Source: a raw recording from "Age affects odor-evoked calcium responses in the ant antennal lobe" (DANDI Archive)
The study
The authors image odour-evoked calcium signals in the antennal lobe of living clonal raider ants (Ooceraea biroi), asking whether odour coding differs between ants about two weeks old (nurse-like) and two months old (forager-like). Ants received five general odorants, two alarm pheromones or paraffin oil solvent; odorants were at 3% or 48%.

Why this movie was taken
It is one of many recordings in that comparison, not selected for its content. A 20-day-old clonal line B worker receives 48% isopropanol, a general odorant, triggered from 2.4 to 7.4 s. GCaMP6s in Orco-positive olfactory sensory neurons reports calcium in their axons in the glomeruli. Right antennal lobe, two-photon; up is lateral, right anterior, though the picture may be rotated or mirrored. Top: mean of 4 planes, 25-70 µm deep; bottom: 85-130 µm. Left: fluorescence, separate contrast per row. Right: dF/F against the first 3 volumes (dark grey none, brighter a rise, black a fall). 40 volumes, 1.21 s apart, 0-47.18 s; 0.385 µm per pixel. Only 8 of 33 planes are used, so some glomeruli are missed. Planes are aligned in x and y only; depth shifts can cause flicker or lobe-wide bright and dark mottling, and bleaching slow dimming.

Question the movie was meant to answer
Does glomerular calcium change around the isopropanol stimulus, and if so where, when and for how long?

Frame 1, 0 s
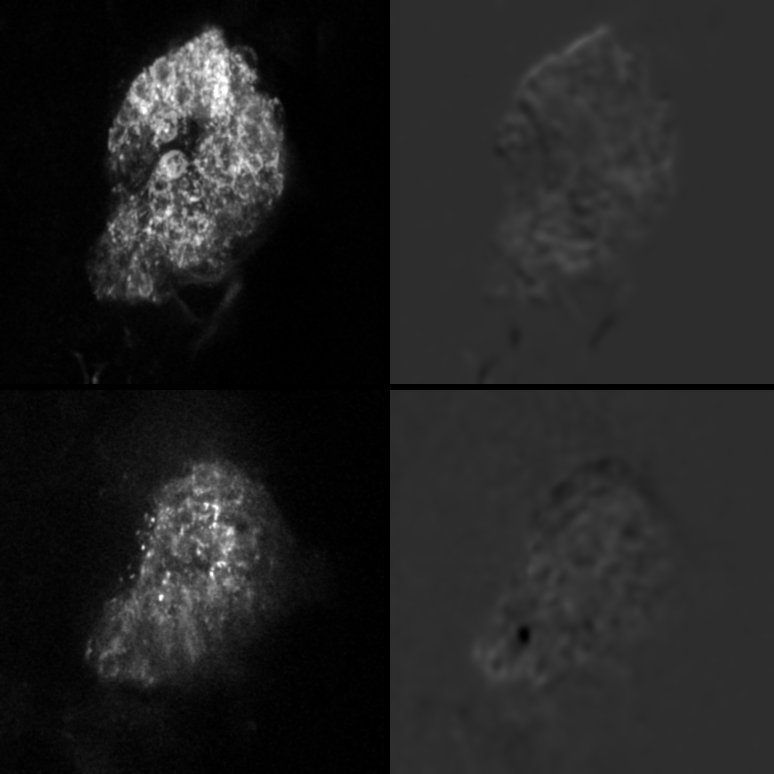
The antennal lobe is the ant's first olfactory relay. Each sensory neuron in the antenna expresses one or a few odorant receptors with the co-receptor Orco, and in insects generally, axons of neurons sharing a receptor converge on one glomerulus. There they synapse onto projection and local neurons. Odorants open the receptor-Orco channels, spikes travel to the axon terminals, and calcium enters there, so GCaMP6s reports sensory input to each glomerulus rather than the lobe's output. Isopropanol at high concentration will test which receptor channels this young worker's neurons use for it, and whether they respond briefly or persistently.

The odour has not arrived, and the terminals are at rest. Resting GCaMP6s already outlines tightly packed glomeruli, many as bright rims around dimmer centres, probably because sensory axons concentrate at the periphery; the dark gap among the superficial glomeruli presumably holds few labelled axons. Thin labelled strands beside the lobe are probably axon bundles. dF/F is nearly flat, with no glomerulus clearly active. One small deep spot lies below its baseline, meaning it was brighter in the next one or two volumes; the third falls at about trigger onset, so early activity, spontaneous activity or tissue movement could explain it.

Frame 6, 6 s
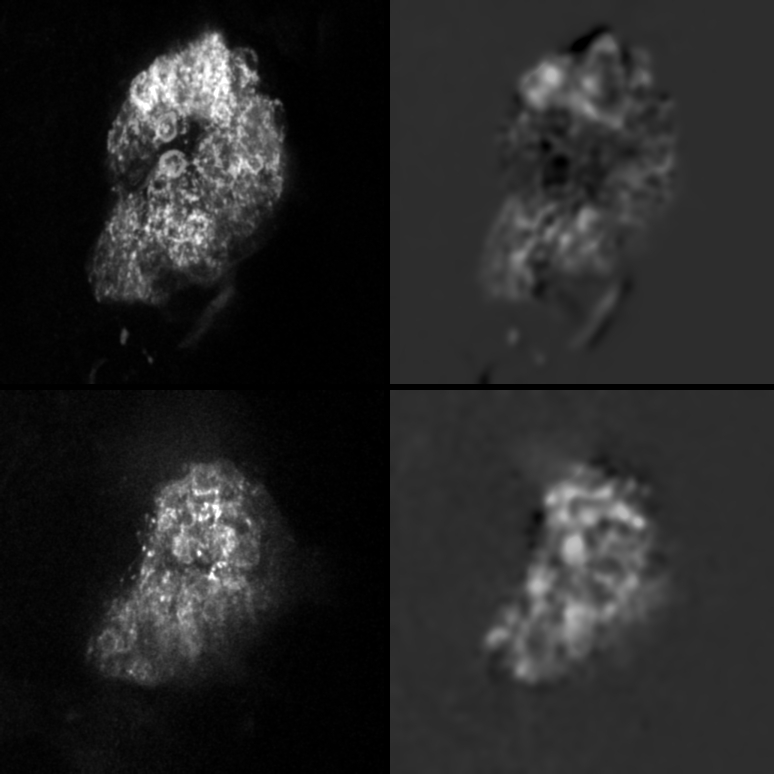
Sensory terminals respond to isopropanol at both depths, while the lobe also moves, so not every change is calcium. dF/F shows no clear rise at 3.6 s, more than a second after the trigger. By 4.8 s a cluster of superficial glomeruli at the nominally lateral end is about 45% above baseline, and it reaches about 60% at 6 s. Odour travel, receptor activation and GCaMP6s's slow rise could together explain the lag.

The movement comes mainly at 4.8 s, when the lobe's lateral margin darkens, the strands outside it change shape and a glomerulus beside the central gap opens into a clearer rim, all signs of a depth shift. The superficial central fall appears in the same volume and therefore need not mean inhibition.

Deep terminals rise mostly afterwards. The deep lobe is only 8% up at 4.8 s but about 30% up at 6 s, and one compact, glomerulus-sized spot goes from about 30% to 95%, while superficial outlines barely change between these two volumes. The superficial medial glomeruli also start to rise at 6 s. Calcium entry explains this better than the shift does. Many glomeruli responding is plausible at 48%, since high concentrations can recruit lower-affinity receptors (PMC10317235, honey bee).

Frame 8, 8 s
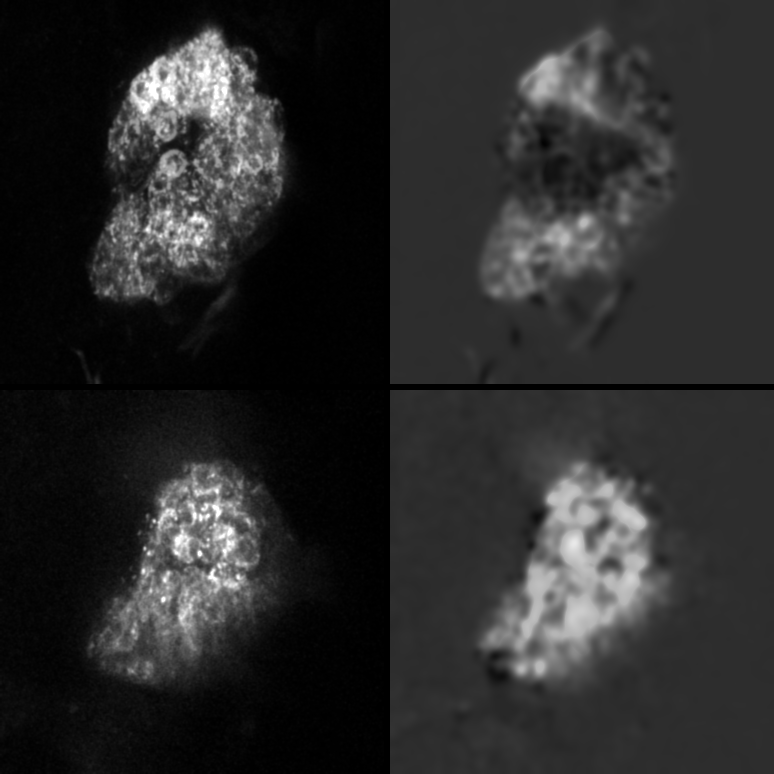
Deep and medial sensory terminals keep gaining calcium as the odour ends. Averaged over the deep lobe, fluorescence is about 45% above baseline at 7.3 s and 60% at 8.5 s, and the compact deep spot nearly triples. A broader deep patch toward the nominally medial end roughly doubles, and the superficial medial glomeruli are up by about 60%. The superficial lateral cluster also peaks near 70% at 8.5 s.

Movement is a poor explanation for this growth. The glomerulus beside the central gap closes partly again, back toward its appearance at rest, and the superficial central fall becomes slightly shallower, so the earlier depth shift is partly reversing while the rises continue. The strands beside the lobe still appear and vanish, so depth motion probably adds local mottling.

The rise outlasts the nominal odour offset at 7.4 s by about a second. Residual odour, continued firing or calcium still being released inside the terminals could sustain it; GCaMP6s adds a lag of its own. None of the main responding groups has begun a clear decay.

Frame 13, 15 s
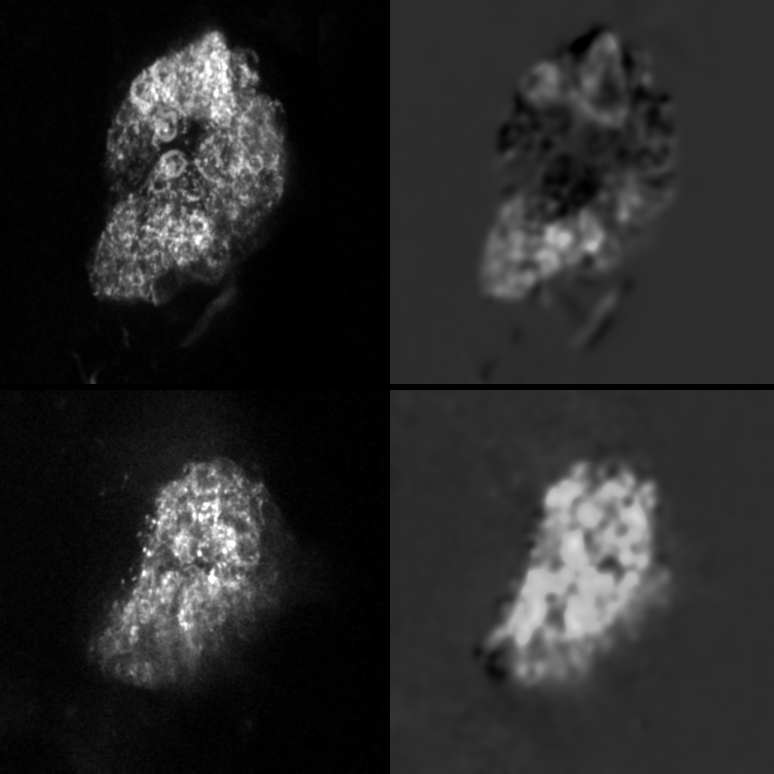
The lobe's responding terminals now separate into two time courses. The superficial lateral cluster is clearing calcium: its rise falls from about 55% at 10 s to 30% at 15 s. Pumps and exchangers removing calcium, followed by GCaMP6s unbinding, would give a fall over seconds. The ring beside the lobe's tip is less certain, because the tip drops below baseline next to it, which suggests displaced tissue.

Deep terminals instead reach their maximum, about 75% above baseline averaged over the deep lobe at 11-13 s, and are only slightly lower at 15 s. The superficial medial glomeruli peak at about 90% near 12 s. The compact deep spot peaks near 11 s at almost three times baseline and then merges visually with neighbours that are still high; it remains about two and a half times baseline at 15 s. The deep medial tip drops only at 15 s.

The lobe still rocks, since the glomerulus beside the central gap opens and closes from volume to volume, yet the deep average stays smooth through it. A maintained depth shift is therefore less likely than lasting calcium. In flies, 5 s odour pulses likewise trigger a delayed release from calcium stores in sensory terminals, with responses of 40-90 s (PMC3226658); whether ants do this is unknown.

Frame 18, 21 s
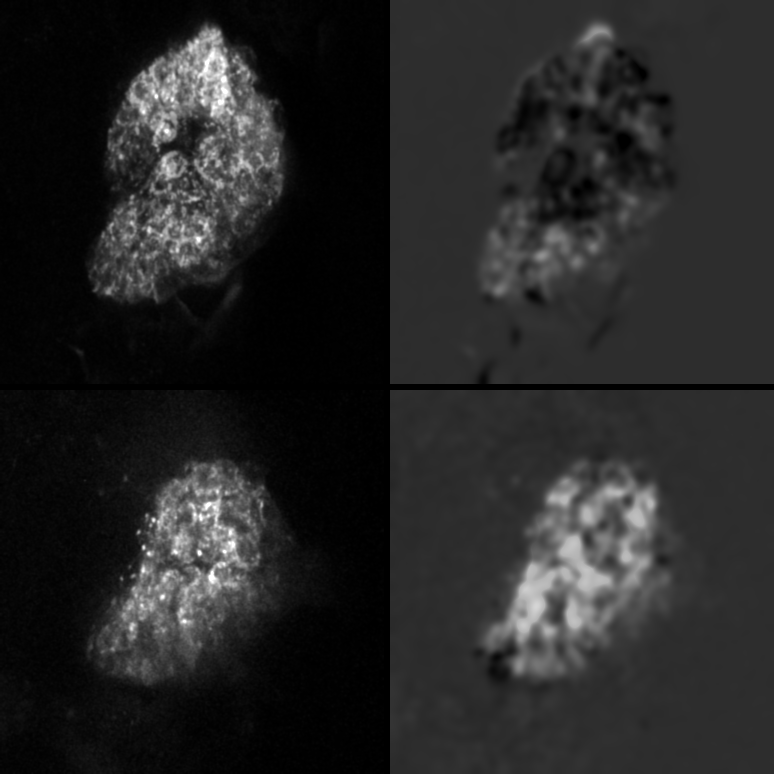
The superficial lateral terminals finish their response while deep and medial terminals clear calcium slowly. The lateral cluster falls from about 15% above baseline at 16 s to baseline at 17-18 s, some 10 s after odour offset. Over the same seconds the deep average only slips from about 65% to 43% above baseline, and the superficial medial glomeruli from about 65% to 50%.

The fused deep rise breaks into separate patches because its parts decay unevenly: glomeruli toward the lateral end are only about 20% up by 21 s, whereas the compact spot is still double its baseline. A patch along the nominally posterior edge peaks late, at 18 s. Receptor channels with different affinities or different terminal calcium handling could produce such differences; bleaching adds a slower common decline.

The ring near the superficial lateral tip follows movement rather than calcium. It fades at 16-17 s, partly returns at 18 s when the tip darkens again, then is lost as the tip brightens. Falls below baseline occupy much of the rest of the superficial lobe, which movement and bleaching explain more simply than inhibition.

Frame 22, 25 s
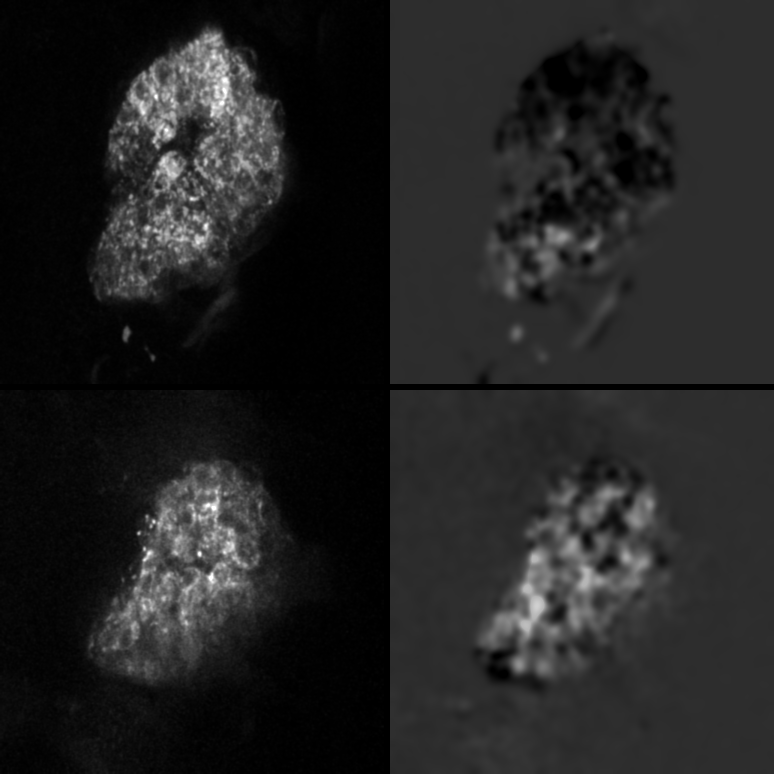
Deep sensory terminals continue to lose calcium slowly, nearly 18 s after odour offset, with bleaching and rocking of the lobe superimposed. The deep average falls from about 35% above baseline at 22 s to 20% at 25 s, but half of the deep lobe is still more than 20% up, and the compact spot is about 60% up. The lateral deep glomeruli have already returned to baseline, and the superficial medial glomeruli shrink to a few bright spots within a group that averages about 30% up.

The superficial lobe outside those glomeruli lies mostly below baseline. A shared dimming of this kind needs no synchronized inhibition: in another recording from the same ant, made without a clear widespread response, the superficial lobe dimmed by about 15% over a similar time. The lateral cluster falls further, to about 25% below baseline, so displaced tissue or reduced resting calcium may contribute there.

Movement is visible. The glomerulus beside the central gap is filled at 22 s, opens at 23 s and fills again at 24-25 s, while the bright crescent at the lateral tip vanishes. The deep average changes little with these swings, so they account for mottling better than for the overall decline. One deep patch along the posterior edge, toward the medial end, fades least and could hold lingering calcium or displaced, brighter tissue.

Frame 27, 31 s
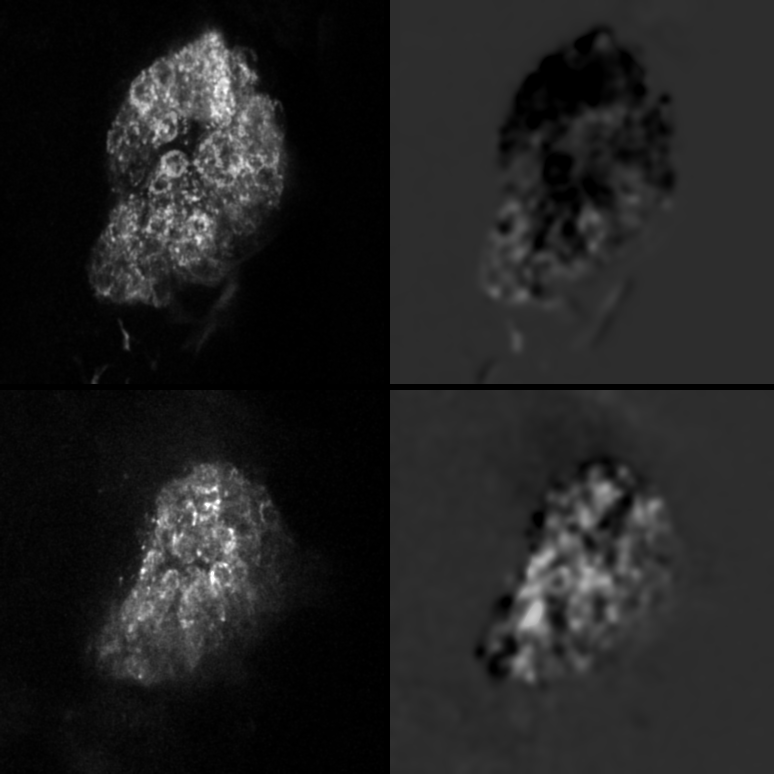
No new odour response is evident, and the slow decline in the deep terminals has nearly levelled off at about 15-20% above baseline. The superficial medial glomeruli end only about 15% up, so most of the calcium that entered there has probably been cleared.

The lobe still shifts in depth. The glomerulus beside the central gap is open at 27-28 s, filled at 30 s and open again at 31 s, when other superficial glomeruli also regain ring outlines. This fits a different optical slice through terminals concentrated at the rim better than a rapid rearrangement of calcium. Deep terminals at the medial tip remain below baseline throughout, with the dark area spreading at 29 and 31 s and retreating at 30 s. A mid-lobe deep spot brightens mainly at 30 s, so it is probably part of this movement.

The deep patch along the nominally posterior edge persists more than 23 s after odour offset, at nearly twice baseline. GCaMP6s unbinding alone is too fast to explain that, with decay rates of 1-5 per second measured in vitro at 20 °C (PMC5138832). Continued calcium entry or release in those terminals, or lasting displacement, would be needed, and the movie does not decide between them.

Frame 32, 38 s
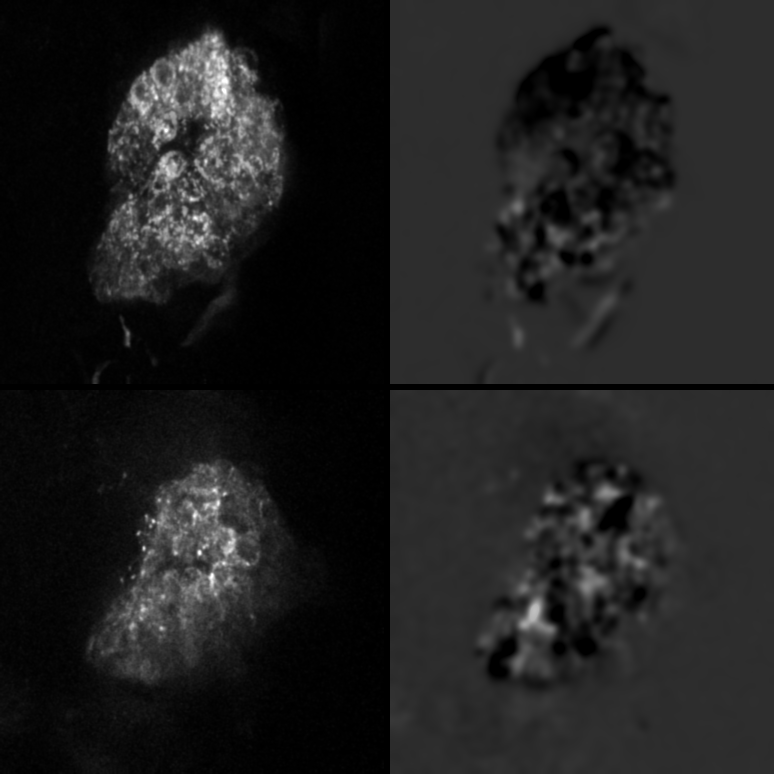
The sensory terminals show no new odour response; the lobe rocks between depths while the deep average drifts down to baseline. The deep rise is broad at 33 s, shrinks at 34-35 s, partly returns at 36 s and shrinks again by 38 s. The glomerulus beside the central gap is an open rim at 36 s but fuller at 35 s and filled at 38 s, and deep glomeruli at the nominally anterior-medial edge darken at those same two times. Renewed firing would not redraw glomerular outlines, and calcium clearance would not reverse like this. Body or muscle movement in the living ant is a probable cause.

These swings change the deep average by only about 5-8%. The underlying decline, from about 12% above baseline to the starting level, therefore probably combines the last calcium clearance with bleaching.

The deep patch along the posterior edge narrows but persists in both positions. A lateral deep glomerulus that was raised during the odour is now about 35% below baseline, more than the lobe as a whole, so slow drift or lowered resting calcium may be acting there besides bleaching. Sustained calcium in the posterior-edge patch remains possible, but both positions may differ from the baseline depth.

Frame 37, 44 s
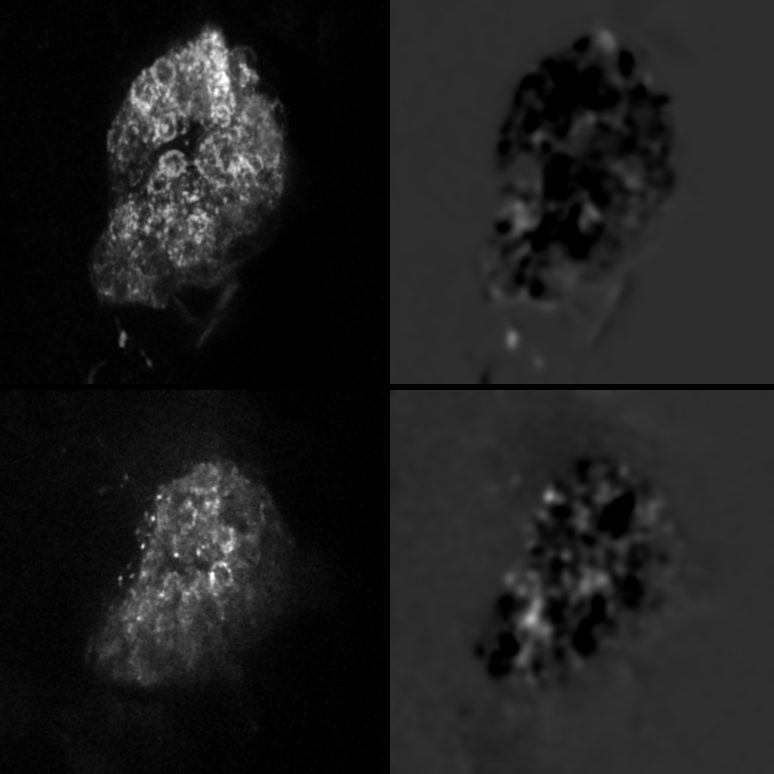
The sensory terminals show no new odour response, and dF/F now sinks slowly below its starting level at both depths. The glomerulus beside the central gap is an open rim at 39-40 s, looks slightly fuller at 41 s and is open again at 42-44 s, so the lobe still rocks but less than before. The labelled structure beyond the medial end dims briefly at 41 s as well, which a changing optical slice explains better than firing.

With that glomerulus similarly open at 39 and 44 s, the deep average still falls from about 3% above to 9% below baseline, and dark patches enlarge toward the nominally anterior-medial side. Bleaching or slow drift probably causes the fall below baseline. Some calcium could still be clearing, because fly sensory terminals can stay active for 40-90 s after a 5 s odour (PMC3226658).

The posterior-edge patch dims but stays well above baseline through these changes, so continuing calcium is possible but unproven. Deep medial glomeruli stay below baseline whether the superficial glomerulus is open or fuller, so their darkness is not set by this rocking alone.

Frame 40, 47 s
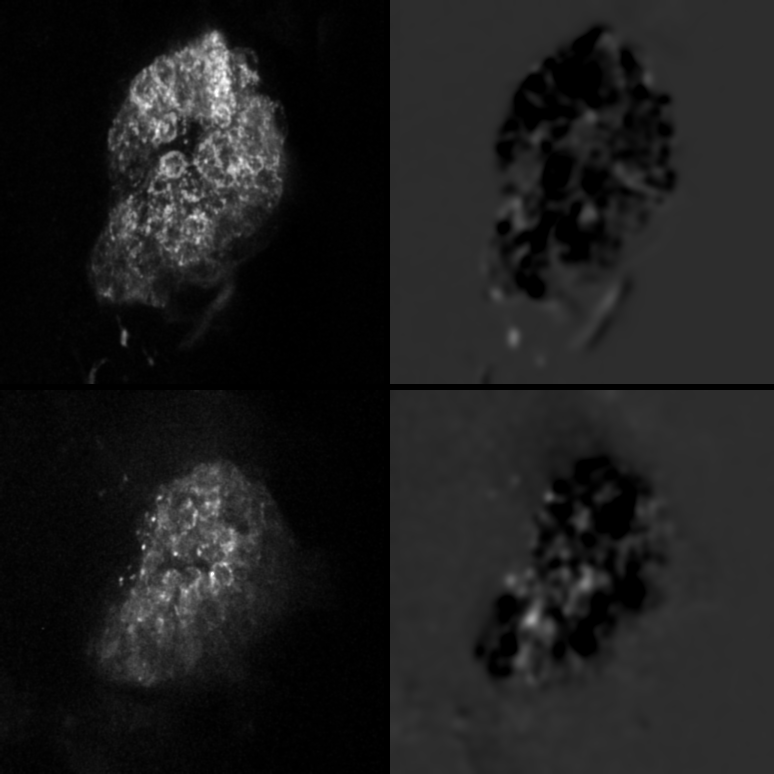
The sensory terminals show no late odour response, and the recording ends with the lobe still shifting in depth. In the superficial centre, the falls below baseline become shallower at 45-46 s and deepen again at 47 s, while the strand beside the lobe changes too. A reversal shared by so many glomeruli fits movement better than inhibition coming and going. The 44 and 47 s slices look alike, yet deep glomeruli toward the lateral end are slightly darker at 47 s, so bleaching or slow drift probably continues. The lobe ends about 15-20% below baseline at both depths; the same ant's lobe dimmed at least as much in a recording without a clear widespread response.

The posterior-edge deep patch is still about 50% up almost 40 s after odour offset, and persistent calcium and displaced tissue remain equally open.

Isopropanol therefore probably drove calcium into many glomeruli with two time courses: a superficial lateral cluster that rose at 4.8 s and was back at baseline by 17-18 s, and superficial medial and deep glomeruli that peaked at 11-13 s and declined over the next 20 s or more. Movement blurs individual glomeruli, so depth-tracked repeats are needed for exact durations.

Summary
Odorants open receptor-Orco channels in antennal sensory neurons, and the spikes that follow let calcium into their axon terminals. GCaMP6s therefore reports input to each glomerulus, not the lobe's output. At rest the labelled terminals formed packed glomeruli, many with bright rims. After the 2.4 s trigger nothing clear happened until 4.8 s, when a superficial lateral cluster brightened by about 45%, the lobe shifted in depth and the superficial centre fell. At 6 s deep and superficial medial glomeruli rose too. The lateral cluster peaked near 70% at 8.5 s and was back at baseline by 17-18 s. The deep lobe peaked later, about 75% up on average at 11-13 s, with a compact spot nearly three times baseline. The deep rise fell to half by about 21 s and reached its starting level near 38 s. Changing glomerular outlines showed the lobe rocking in depth until 47 s, but these swings barely altered the deep average. Bleaching and drift explain most late falls below baseline better than inhibition.

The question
Yes: calcium probably rose in many glomeruli. The superficial lateral cluster was raised from 4.8 s to about 16 s. The superficial medial glomeruli were raised from 6 s and the compact deep spot from 4.8 s, both peaking near 11-12 s and still up by about 30% and 60% at 25 s. At moments when the superficial glomeruli looked much alike (0, 16, 29 and 41 s), the deep average was 3% up, then 64%, 19% and 4% below, so it rose and decayed without a matching change in the superficial slice. A second isopropanol recording from this ant and recordings from two other ants also show a broad deep rise; this ant's 4-methyl-3-heptanol recording and an older ant's 3% ethanol recording do not. Exact durations of single glomeruli, their identity and odour specificity remain open, because depth was not tracked and no solvent recording was available.

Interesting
1. The lateral cluster was back at baseline about 10 s after odour offset, whereas medial and deep glomeruli took 20 s or more. Lingering odour alone would have to spare one group, so receptor affinity or calcium release from stores may differ; in flies, 5 s odours trigger such release in sensory terminals and responses of 40-90 s (PMC3226658). The difference is fairly clear, the cause a guess. Depth-tracked repeats with several odour durations and store blockers would test it.

2. The lobe's depth shift became evident at 4.8 s, during odour delivery, but it recurred later without another nominal pulse. The lobe also moved in this ant's 4-methyl-3-heptanol recording, without a broad calcium rise. A strong odour might provoke muscle contraction, or the timing may be chance. Movement is fairly certain; an odour cause is a weak guess. Filming body muscles during isopropanol, solvent and no-pulse trials would separate these.

3. Two bright puncta along the deep lobe's posterior edge remain recognizable from 0 to 47 s and do not follow the deep rise, nor do they end dimmer than they began. This makes responding axon swellings unlikely and favours autofluorescent granules or other structures that do not report calcium. Their stability is fairly clear, their identity unknown. Imaging ants without GCaMP and anti-GFP staining would distinguish these.

